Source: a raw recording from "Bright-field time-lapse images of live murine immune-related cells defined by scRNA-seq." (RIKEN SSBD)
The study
The depositors filmed single live mouse cells in bright field, then isolated each with an automated cell picker and assigned its type by single-cell RNA sequencing. One set covers three cell lines (T cell, leukemia, hematopoietic progenitor), apparently imaged as a mixture (inferred from the file name); another covers primary CD4+ T, CD8+ T and B cells.

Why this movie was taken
It is one of many recordings linking a cell's label-free appearance over time to its sequenced type; it was not chosen for a particular event. The filmed cell was typed as T cell line; any other cell in view is of unknown type. Greyscale transmitted light, one focal plane, Nikon Ti2-E, 20x objective; there is no fluorescent marker, and brightness is optical contrast that depends on focus. 30 frames, 1 min apart, 0 to 29 min. The field is 32 x 32 µm, enlarged 4x from 100 x 100 pixels (0.08 µm per pixel as shown), with fixed contrast and no averaging. The crop appears re-centred on the cell in each frame (inferred), so travel across the dish cannot be read, and neighbours or debris may shift because the crop moves. No treatment is recorded; medium, temperature and substrate are unknown.

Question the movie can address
What do the cell's shape, outline, internal texture and any contact with neighbours do over 29 min, if anything?

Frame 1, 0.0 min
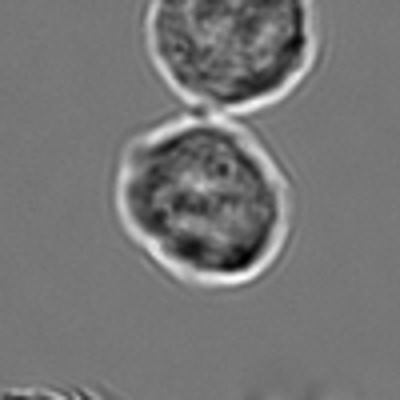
The filmed cell belongs to a mouse T cell line, a cycling lymphoid cell that typically grows in suspension. Such a cell usually has a large nucleus filling most of its volume, with a thin rim of cytoplasm holding mitochondria and vesicles. Beneath the membrane, an actomyosin cortex sets its shape: even tension keeps it round, while local weakening or actin assembly lets it bulge, ruffle or polarise. With no label and no recorded treatment, the movie asks what this cortex, the cell's contents and its contacts do unprompted over half an hour.

At the start the cell is compact, about 12–13 µm across, as expected for a proliferating line rather than a small resting lymphocyte. Its continuous, sharp outline and richly granular interior suggest an intact membrane. The cortex is not uniformly taut, since the outline is slightly angular, with a low, paler shoulder on one flank that is probably a shallow protrusion. The dark interior patches could be organelles or chromatin; bright field cannot separate them, and I see no clear nuclear boundary.

The cell touches a similarly sized neighbour of unknown type at one narrow point. Neither flattens against the other, so this looks like limited adhesion or chance contact rather than a broad synapse; a remnant of recent division remains possible.

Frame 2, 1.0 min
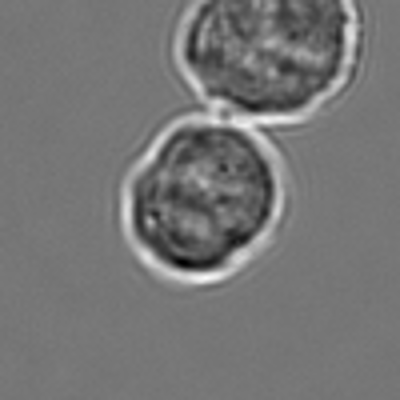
The T cell is remodelling its cortex within a minute, while the pair turns slightly as a unit. The pale shoulder has been drawn in or filled, leaving a smoother bulge on that flank, while the opposite lower flank has flattened into a shallow notch with a faint fringe outside it. Loss of one bulge alongside a new inward bend suggests local shifts in actomyosin tension and actin assembly, rather than swelling of the whole cell. The fringe could be a thin protrusion, though rotation or a focus change could contribute.

Inside, one small dark granule and the coarser patches around it largely keep their arrangement, but the whole pattern is turned by about 12–14°. The contents are therefore not being mixed over this minute; the cell itself has rotated. Curved lines now run inside the margin, perhaps the edge of a large nucleus, but they could also be optical fringes.

The neighbour swings by nearly the same angle in the same sense, about 13°, and both stay joined at the same small spot. That favours a real attachment, able to turn both cells together, over simple chance contact, but does not distinguish adhesion from a division remnant.

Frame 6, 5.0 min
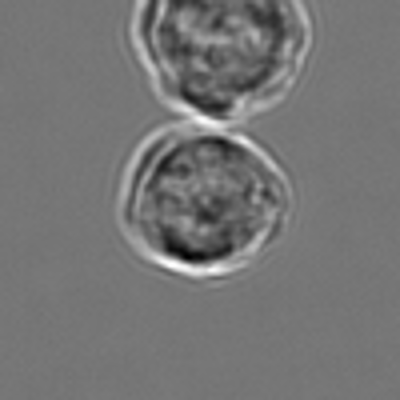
The T cell keeps redistributing its cortical activity around the perimeter instead of settling on one front. The notch does not last: the outline becomes angular, rounds up by 4 min, and by 5 min widens slightly into a low, blunt point on one flank. Pale margins now separate parts of the outline from the granular body. The one beside the point may be a thin, organelle-poor protrusion or shallow bleb, driven by actin assembly or by pressure where the cortex is weak. The smooth doubled line on the opposite flank is less secure, because the neighbour shows one on its matching side at 5 min, as a shared tilt or focus shift would produce.

The interior pattern changes from minute to minute, and the granule noted earlier can no longer be identified. Organelle movement or rolling of the cell could explain this.

The neighbour sends a smooth lobe toward the contact at 4 min, no longer distinct a minute later. Its position swings back and forth through about 15–20° while the junction stays narrow, so the attachment either bends or turns with the pair, without a spreading synapse.

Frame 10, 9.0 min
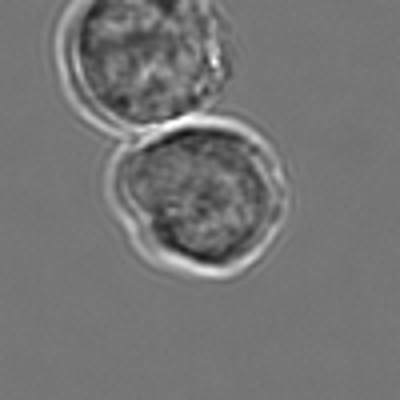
The T cell pushes out and takes back one sizeable protrusion on the flank that was pointed at 5 min. That flank becomes a squared shoulder at 6 min, then a pale, rounded lobe at 7 min, marked off from the granular body by a bright line. By 8 min granular material reaches into it and the cell is pear-shaped; by 9 min the lobe is gone. This sequence fits a bleb: pressure drives clear cytoplasm out where the cortex is weak, contents follow, and a rebuilt actomyosin cortex pulls it back. An actin-driven protrusion remains possible, because the cortex itself is unseen. The opposite flank is now notched below a bulge, so activity has again changed sides.

The cells stay linked by a short, narrow bridge from 6 to 8 min, then press together along several micrometres at 9 min. The narrow contact noted earlier is therefore not fixed, although partial overlap could mimic this broadening, and one frame cannot establish a synapse.

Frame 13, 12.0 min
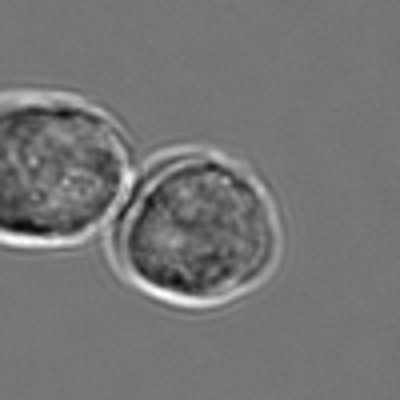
The T cell keeps shifting cortical activity around its edge while its neighbour begins to travel around it. At 10 min the granular body rounds up and leaves a pale crescent beside the junction. A minute later the crescent has thinned and the outline is squarish, indented on two roughly opposite flanks. By 12 min the indentations have mostly smoothed out, and a doubled margin lies along the contact side. A similar doubled line ran along an overlapping flank from 4 to 8 min, when the neighbour sat elsewhere, and the neighbour carries one itself now. It is therefore more likely a tilt or focus effect than a protrusion recruited by the contact, though a broad, shallow bleb is not excluded.

The close apposition seen at 9 min shrinks to a narrow bridge by 10 min, so it was not a maturing synapse. The neighbour then swings about 45° around the T cell, mostly after 10 min, and becomes more oval without separating. The attachment therefore pivots, slides or turns with a rolling T cell. At 12 min the facing edges lie close again over a few micrometres, with a dark gap and the doubled margin between the granular bodies.

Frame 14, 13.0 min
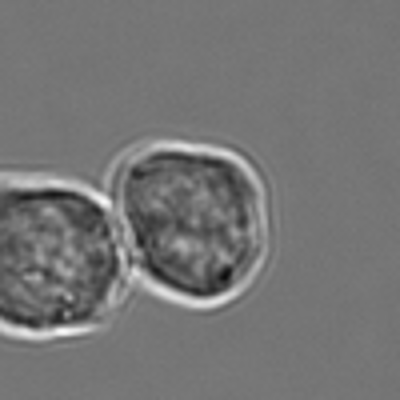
The T cell and its neighbour tighten their contact as the neighbour keeps travelling around it. The neighbour swings about 35° farther in the same direction as over the previous two minutes, and the dark gap between the cells at 12 min gives way to edges pressed together over about 5 µm. The T cell's facing side is now nearly straight, so adhesion or compression probably flattens its cortex there. Overlap could contribute, and the similar closeness at 9 min was lost within a minute, so this is not yet a stable synapse.

The doubled margin, which ran along the contact at 12 min, stays on its old flank and now shows mainly beyond one end of the junction. It does not follow the neighbour, which argues against adhesion recruiting it; a line that keeps its side of the cell is more likely tilt or focus than a protrusion. It therefore cannot show whether the contact slid or the pair turned. At the other end, a small pale fold borders the neighbour, probably a ruffle of uncertain ownership. The T cell's outline is angular again, with a slightly dented top, so cortical tension remains uneven.

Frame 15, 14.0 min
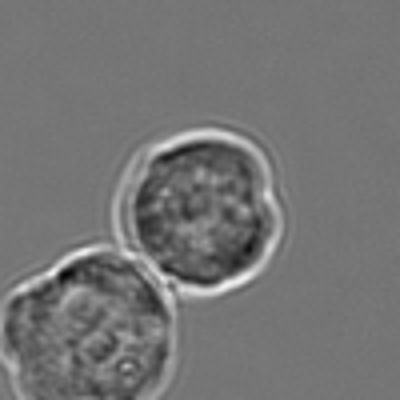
The T cell and its neighbour keep their broad contact while the neighbour travels on around it. The neighbour swings about 35° farther in the same direction as over the previous minute, yet the facing edges stay straight and pressed together along about 5 µm. Unlike the apposition at 9 min, this one has lasted into a second frame, which favours adhesion holding the flattened cortices together, though two frames do not make a synapse.

Whether the T cell turned too is unclear. A dark peripheral patch near the far side, if it is the same one, shifts by a similar angle, but the rest of the interior shows no matching rotation. The junction may therefore have slid or rolled around the T cell instead of the pair turning as a unit. The doubled margin lengthens into a crescent but stays on its former flank, which fits tilt or focus better than a protrusion tied to the contact.

On the opposite flank, a new notch borders a small, pale-edged bulge, probably an early bleb, while the dented top rounds out. Cortical weakening and tightening thus continue away from the contact.

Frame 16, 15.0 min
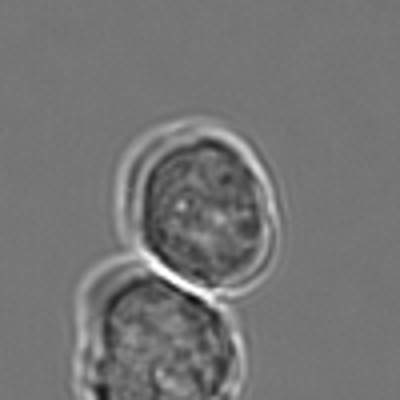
The T cell and its neighbour are broadening their contact as they pivot. Their straight, shared edge has lengthened from about 5 to 7 µm and has now lasted three frames, strengthening the case for adhesion with flattened cortices. The neighbour swings roughly 25° farther, but one end of the junction shifts little while the other advances around the T cell. This resembles zippering or rolling into contact more than rigid rotation. Without labels, it still cannot be called an immune synapse.

The T cell's doubled margin widens on the flank it has held for several minutes, and a thinner one extends from the former notch down to the junction. The granular body looks narrower and more oval, and the small bulge seen at 14 min has merged into a smoother edge rather than growing. The neighbour gains a margin on the same side as the T cell's wider one. Parallel margins that keep their side as the pair turns point to a shared tilt or focus effect, which could also sharpen the contact line. A shallow bleb or thin actin-rich sheet remains possible only for the new, thinner margin by the old notch.

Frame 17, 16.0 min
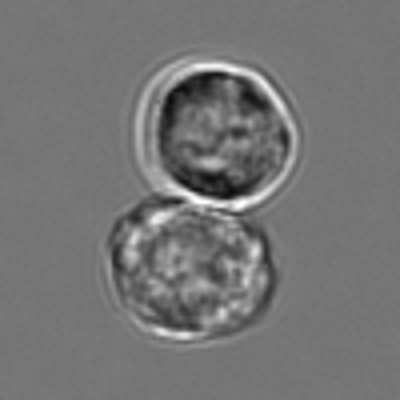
The T cell and its neighbour remain attached, but the flattened junction of the last three frames gives way to a curved one. The T cell's facing side bulges convexly and its granular body becomes rounder and broader, consistent with a more evenly tensioned cortex. The long-standing doubled margin stays on its flank as a narrower crescent, and the thinner one opposite disappears; with focus changing this much, neither need be a sheet or bleb being pulled in. A low corner persists on one flank.

The pivoting nearly stops, with the neighbour turning only about 5–10°. Its border now appears dark with bright peripheral patches while the T cell's stays bright, so the two probably sit at different heights. The T cell may therefore overlap its neighbour slightly, making the contact length, still several micrometres, uncertain. This weakens the earlier suggestion of zippering. The neighbour's patches could be organelles or vesicles around a central nucleus, but no nuclear boundary is certain.

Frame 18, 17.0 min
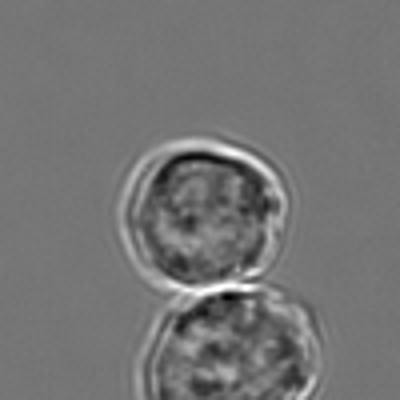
The T cell and its neighbour stay attached but now seem to lie more nearly level. Both borders are bright, and their centres are roughly 1–2 µm farther apart in projection, although the neighbour is partly out of view. That fits overlap at 16 min relaxing as the pair tilted or rolled. The neighbour swings about 20° toward the T cell's cornered flank, and the contact, still probably 4–5 µm, now bends slightly into the T cell. Neither cortex is clearly winning this contact, and it has not spread.

On that flank, the granular body has retreated from the outer edge and left an uneven pale margin. One dark knob reaches across it, and a small bright fold lies near the junction. This is probably a new shallow bleb or ruffle into which contents are entering, or from which they are being withdrawn. The crescent on the other flank persists. The neighbour again shows a similar margin on the crescent's side, so focus may exaggerate both. Changed contrast prevents tracking of individual organelles.

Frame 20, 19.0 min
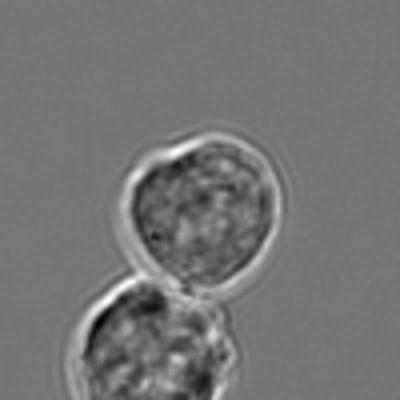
The T cell resolves its uneven flank, then makes a new dent elsewhere, so cortical tension is still shifting locally. By 18 min the dark knob and fold are gone and a smooth doubled margin wraps most of the cell, consistent with the small bleb or ruffle having been absorbed. The side next to the junction is straightened. By 19 min that side bulges out again, the margin over the top has thinned, and a notch appears roughly opposite the contact. The granular body tapers toward the neighbour, probably through uneven contraction or pull from the attachment.

The neighbour reverses its previous swing, turning about 30°, mostly in the second minute. The cells stay attached, but a pale zone now separates their granular bodies along about 6 µm, crossed by a small dark spot. This could be overlapping thin margins with a cytoplasmic strand or tether, so true contact may be narrower. The neighbour's free flank becomes knobbly, suggesting ruffling or small blebs there too. The T cell's finer texture may reflect rolling or focus.

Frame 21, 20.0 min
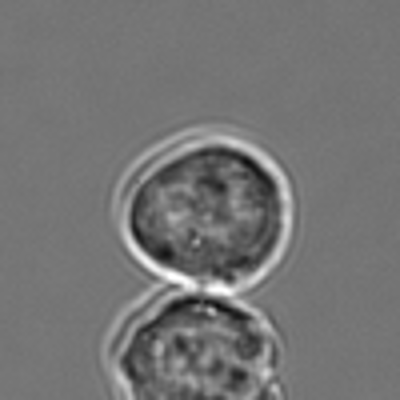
The T cell relaxes its dent and regains a smooth cortex, with the flank opposite the contact now evenly curved. Its granular body has changed from tapering toward the neighbour to a rounded oval slightly broader along the junction, so the uneven contraction or pull inferred a minute ago was brief, although rolling could also change its profile.

The neighbour reverses again, swinging about 13° back against its latest direction without detaching, so the pair is now rocking to and fro instead of travelling one way. The facing granular bodies both look convex, with a bright zone between them, which argues against a broad, flattened synapse. A faint dark line crosses this zone near the previous dark spot, consistent with a persistent strand or tether, but it could be a gap between overlapping edges.

Doubled margins appear on the same side of both cells, making a shared focus or tilt effect more likely than coordinated protrusion. Dark spots near the T cell's contact may be organelles, but they cannot be traced reliably.

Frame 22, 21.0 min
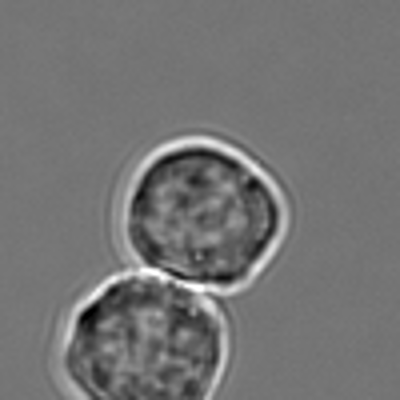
The neighbour swings roughly 20° around the T cell, and the pair returns to a straighter, closer contact. The facing edges now share a slanting bright border about 5 µm long, and the dark line crossing the junction is gone. Any tether there was therefore either short-lived or was a gap between overlapping edges.

One small bright granule in the T cell, if it is the same one, stays near the contact side without turning with the neighbour. A similar speck in the neighbour shifts away from the junction. This fits the neighbour rolling or sliding over the T cell better than rigid rotation of the pair, but it rests on unconfirmed granules.

The T cell trades its smooth oval for a blunt corner between two flattened flanks, so cortical tension is again uneven. The doubled margins fade together on both cells, supporting the earlier suspicion that focus or tilt contributed to them.

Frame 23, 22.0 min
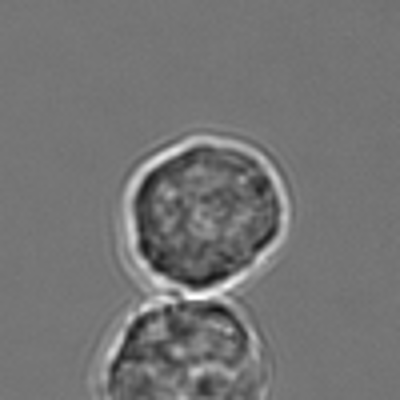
The T cell and its neighbour loosen their broad contact without separating. The roughly 5 µm straight border shrinks to a bright bridge of about 2–3 µm, with a small dark gap beside it, while the T cell's facing side changes from flat to bluntly convex. This probably reflects peeling of weak adhesions as cortical tension rounds that side, though a tilt of the pair could also narrow the junction. Once more, a close contact fails to become a lasting synapse.

The neighbour swings about 15° around the T cell, but a dark peripheral granule with a bright speck beside it stays almost still on the T cell's far flank. The T cell therefore probably did not turn with the neighbour, which strengthens the case for a sliding or rolling attachment.

The T cell's cortex also redistributes tension: one upper flank rounds out, while the other becomes flat to slightly concave beside a new low apex. The flattened flank near the junction persists.

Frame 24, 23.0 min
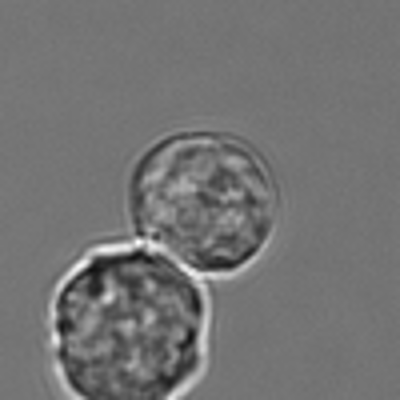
The T cell rounds up as the pair tilts, and the contact broadens again. Its low apex and flattened flanks are replaced by a nearly circular outline about 12 µm across, flattened only where the neighbour presses in. This suggests more even cortical tension, although defocus could hide small corners.

The T cell's border turns mostly dark while the neighbour's stays bright, the reverse of 16 min, and their centres come roughly 1 µm closer in projection. The pair has therefore probably rocked the opposite way, leaving the cells at different heights and perhaps overlapping. The bridge becomes a slanting edge of about 5–6 µm, but overlap may inflate it, so renewed adhesion is not proven.

The neighbour swings about 20–25° and now looks faceted, suggesting uneven cortical tension there too. It shows a dark granule beside a bright speck, like the pair seen in the T cell at 22 min. Such pairs are evidently not unique, which weakens the inference that the T cell stayed unrotated.

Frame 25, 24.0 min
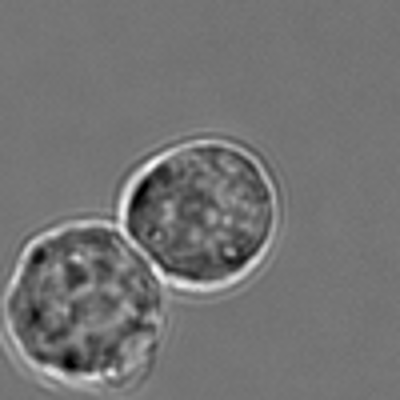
The T cell and its neighbour keep a broad contact as the pair rocks level again. The T cell's border is bright once more, like most of the neighbour's, yet the shared edge is still straight over 5–6 µm and the centres are no farther apart. The length seen at 23 min was therefore probably not just overlap, and adhesion or compression again flattens both cortices. The neighbour swings roughly 20–25° farther, so the contact still permits pivoting, and two frames do not make a synapse.

The T cell loses its near-circular outline: the flank beside the junction straightens while the far side stays rounded, as if the body were drawn slightly toward the contact. A dark patch under that flank could be clustered organelles or an optical edge effect.

Away from the junction, the neighbour has a pale lobe about 3–4 µm across, with an uneven, weakly bright border and a bright granule at its base. That flank was a plain facet at 23 min, so this is probably a new bleb or ruffle, though rolling could have exposed it.

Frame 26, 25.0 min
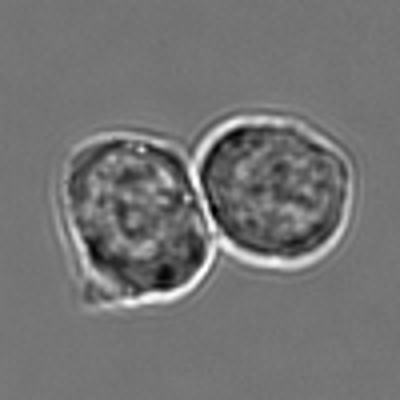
The T cell and its neighbour hold their broad contact for a third frame while still pivoting. The crop has jumped to centre on the pair, so I take the T cell to be the smoother one, from its continuing place in the pair's turn. The shared edge stays straight over about 6 µm as the neighbour swings roughly 25–30°, so adhesion probably keeps both cortices flattened while the junction slides or turns. Equally broad contacts lasted about as long at 13–15 min and then loosened.

The T cell's straightened flank beside the junction rounds out and its dark patch disappears. A new flat facet, ending in a blunt corner, forms on its far upper side, so cortical tension has probably shifted again, although rolling could have carried the facet there.

The neighbour's rounded lobe is gone, and a pale, pointed corner about 3 µm across lies farther around its free edge, cut off from the granular body by a dark line. If it is the same structure, the neighbour turned more than the contact did. The pointed shape favours an actin-supported ruffle or a tugged membrane fold over a simple bleb.

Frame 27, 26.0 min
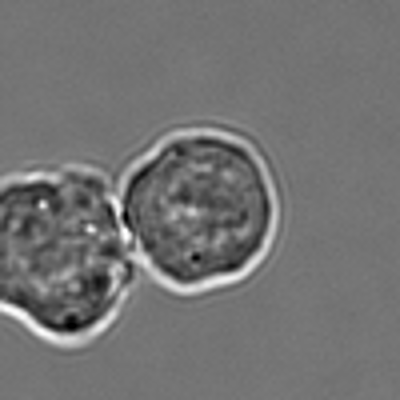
The T cell and its neighbour begin to loosen their broad contact, as they did after similar contacts at 13–15 min. The straight 6 µm border shortens to about 4–5 µm and breaks into bright segments with a dark gap, ending in a small spike between the cells. Adhesion is probably peeling unevenly and leaving local attachments, although tilt could break up the line. Pivoting slows to perhaps 5–10°, hard to measure with the neighbour partly out of view.

The T cell's upper facet rounds out, while a shallow dent appears on the upper flank nearer the neighbour and a blunt point forms below, so cortical tension again shifts or the cell rolls.

The neighbour changes more: a pale lobe and a small fold flank opposite ends of the junction, and its lower edge becomes concave, suggesting blebbing or ruffling with local contraction. If its two bright granules are the same ones, one has moved about 1.5 µm inward from the junction, through organelle movement or rolling. The pointed corner is no longer seen, but that side is cropped.

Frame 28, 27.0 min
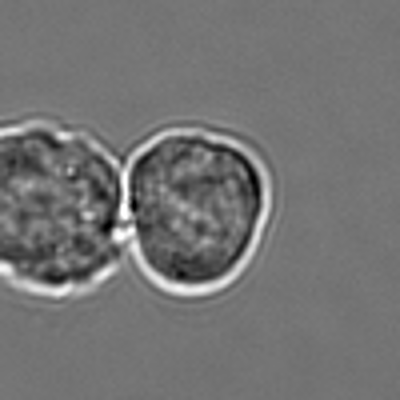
The T cell and its neighbour tighten their contact again instead of peeling apart. The broken border becomes a nearly continuous, straight edge about 4 µm long, with a bright knob beyond a thin gap. The loosening at 26 min was therefore partial or partly a tilt effect. Adhesion or compression probably flattens both cortices, leaving a small fold, tether or trapped space at one end.

The neighbour swings roughly 17–20° around the T cell, and the T cell's own internal pattern turns about 20° in the same sense. The pair therefore pivots largely as a unit this time, as attached cells would, with little net sliding at the junction. If the neighbour's two bright granules are the same ones, the line between them turns about 40°, so the neighbour may also have rolled, or its organelles moved independently.

The T cell loses its dent and lower point, becoming a smooth oval about 1 µm narrower along the axis through the neighbour. Its cortical tension has probably evened out, though rolling could change its profile. The neighbour's pale lobe and fold are gone, consistent with retraction, but its free edge stays uneven.

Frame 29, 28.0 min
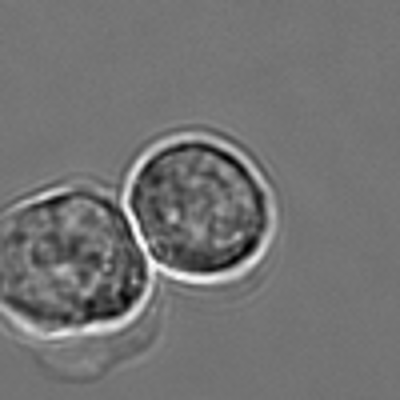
The neighbour spreads a broad, thin protrusion from its free flank while the T cell rounds up and stays attached. The protrusion, absent a minute ago, is about 10 µm wide and reaches about 3–4 µm out. Its faint contrast, lobed edge and lack of granules suggest a thin, actin-driven sheet or ruffle. A broad bleb lying out of focus remains possible, and rolling could have brought an existing sheet into view.

The T cell changes from an oval to a nearly round profile about 12 µm across, consistent with evened cortical tension, though rolling could contribute. Its contact side stays flat, and the shared edge lengthens from about 4 to 5–6 µm. The gap and bright knob are gone, so a fold or trapped space there probably closed or was drawn in.

The neighbour swings about 25° around the T cell as the junction turns similarly. Its two granules, if the same, turn about 35° in that sense, again allowing some rolling.

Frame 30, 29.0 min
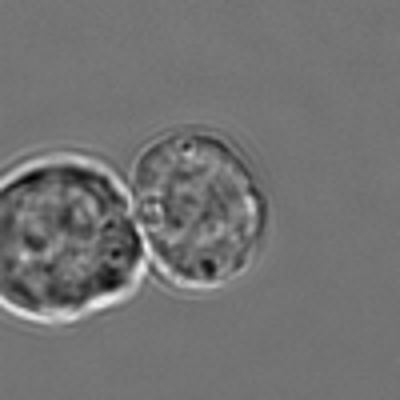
The neighbour loses its broad, thin protrusion within a minute while staying attached to the T cell. Retracting 3–4 µm that fast is plausible for a ruffle or bleb, so the "spreading" at 28 min was at most transient. The sheet could also have rolled under the cell or left focus. A shallow dent on that flank is compatible with local contraction.

The T cell's border turns thin and mostly dark while the neighbour's stays bright, so the pair probably rocked to different heights again, as at 23 min. The T cell's profile becomes oval, with a blunt corner opposite the contact, suggesting uneven cortical tension or rolling. A ring-like spot beside the contact and several dark granules stand out more sharply, probably vesicles or organelles revealed by the focus change; a fainter ring-like spot was already present near the contact at 28 min, though it need not be the same one.

The neighbour swings only about 10–15°, and the shared edge shortens from 5–6 to about 4 µm. Across the half hour, the pair stays linked by a pivoting contact that repeatedly broadens and narrows, while the cells' centres draw from about 14 to 11 µm apart. The contact tightens overall without clearly maturing into a synapse.

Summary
A cultured T cell is shaped by its actomyosin cortex: where tension falls or actin assembles, the edge bulges, and contraction pulls it back. This cell stayed intact, about 11–13 µm across, and neither divided nor settled on one leading front. Its outline instead changed minute by minute: a shoulder at 0 min, a pale lobe that filled and vanished at 7–9 min (probably a bleb), a dent at 19 min, near-round profiles at 23 and 28 min, and an oval at 29 min.

The cell stayed linked to a neighbour of unknown type. The neighbour wavered, then travelled about 215° around it in one direction from 3 to 17 min, and afterwards rocked back by about 90°. Their contact fluctuated between a narrow point (0 min, 6–8 min) and broad, flattened edges (13–15 min, 23–25 min), but tightened overall: the centres drew from about 14 to 11 µm apart and the pale zone between the cells thinned from about 2 to 1 µm. Weak adhesion probably held the pair. In two intervals (0–1 and 26–27 min) the T cell's interior turned with the neighbour, so the pair moved as a unit; elsewhere sliding and rolling cannot be separated. The neighbour also made short-lived lobes and a broad sheet at 28 min. A doubled margin kept to one side of both cells at 4–20 min, so it is more likely tilt or focus than protrusion.

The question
The movie answers the question partly. Shape and outline changed repeatedly without lasting polarisation; the 0, 19, 24 and 29 min frames show a shoulder, a dent, a rounder profile and an oval. Contact with the neighbour appeared to persist but varied, from a point at 0 min to broad edges at 13 and 24 min, then a shorter edge at 29 min. It became closer with time but never clearly matured into a synapse.

Internal texture also changed, but in most intervals rolling and focus prevent separation of organelle movement from changes of view. A single plane leaves contact area uncertain, and overlap could contribute to the closer spacing. The crop jumped to centre on the pair at 16 and 25 min, so from 16 min the T cell's identity rests on continuity of position.

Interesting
1. The cells pivoted through large angles without visibly separating and drew about 3 µm closer, although straight, flattened edges lasted only about three frames at a time. This could mean weak adhesion that gradually accumulates, a tether, or a remnant of division. I am fairly sure of the persistent association and the approach, but not of their cause. Integrin blockade, membrane and midbody labels, and filming from before contact would separate these.

2. The T cell's 7–9 min lobe first looked clear, then filled with granules and disappeared, as expected of a bleb; blebs elsewhere retract over 1–2 min (PMC4632591). My confidence is moderate, since rolling could contribute. F-actin and membrane reporters should show an initially actin-poor bulge regaining its cortex; myosin inhibition should reduce such events.

3. The neighbour's free edge formed knobs (19 min), a lobe (24 min) and a sheet (28 min), often looking more active than the T cell's. This could reflect a different cell type or state. I am moderately sure of the edge changes but unsure of their meaning. Sequencing both partners and comparing contacting with isolated cells in 3D would test it.

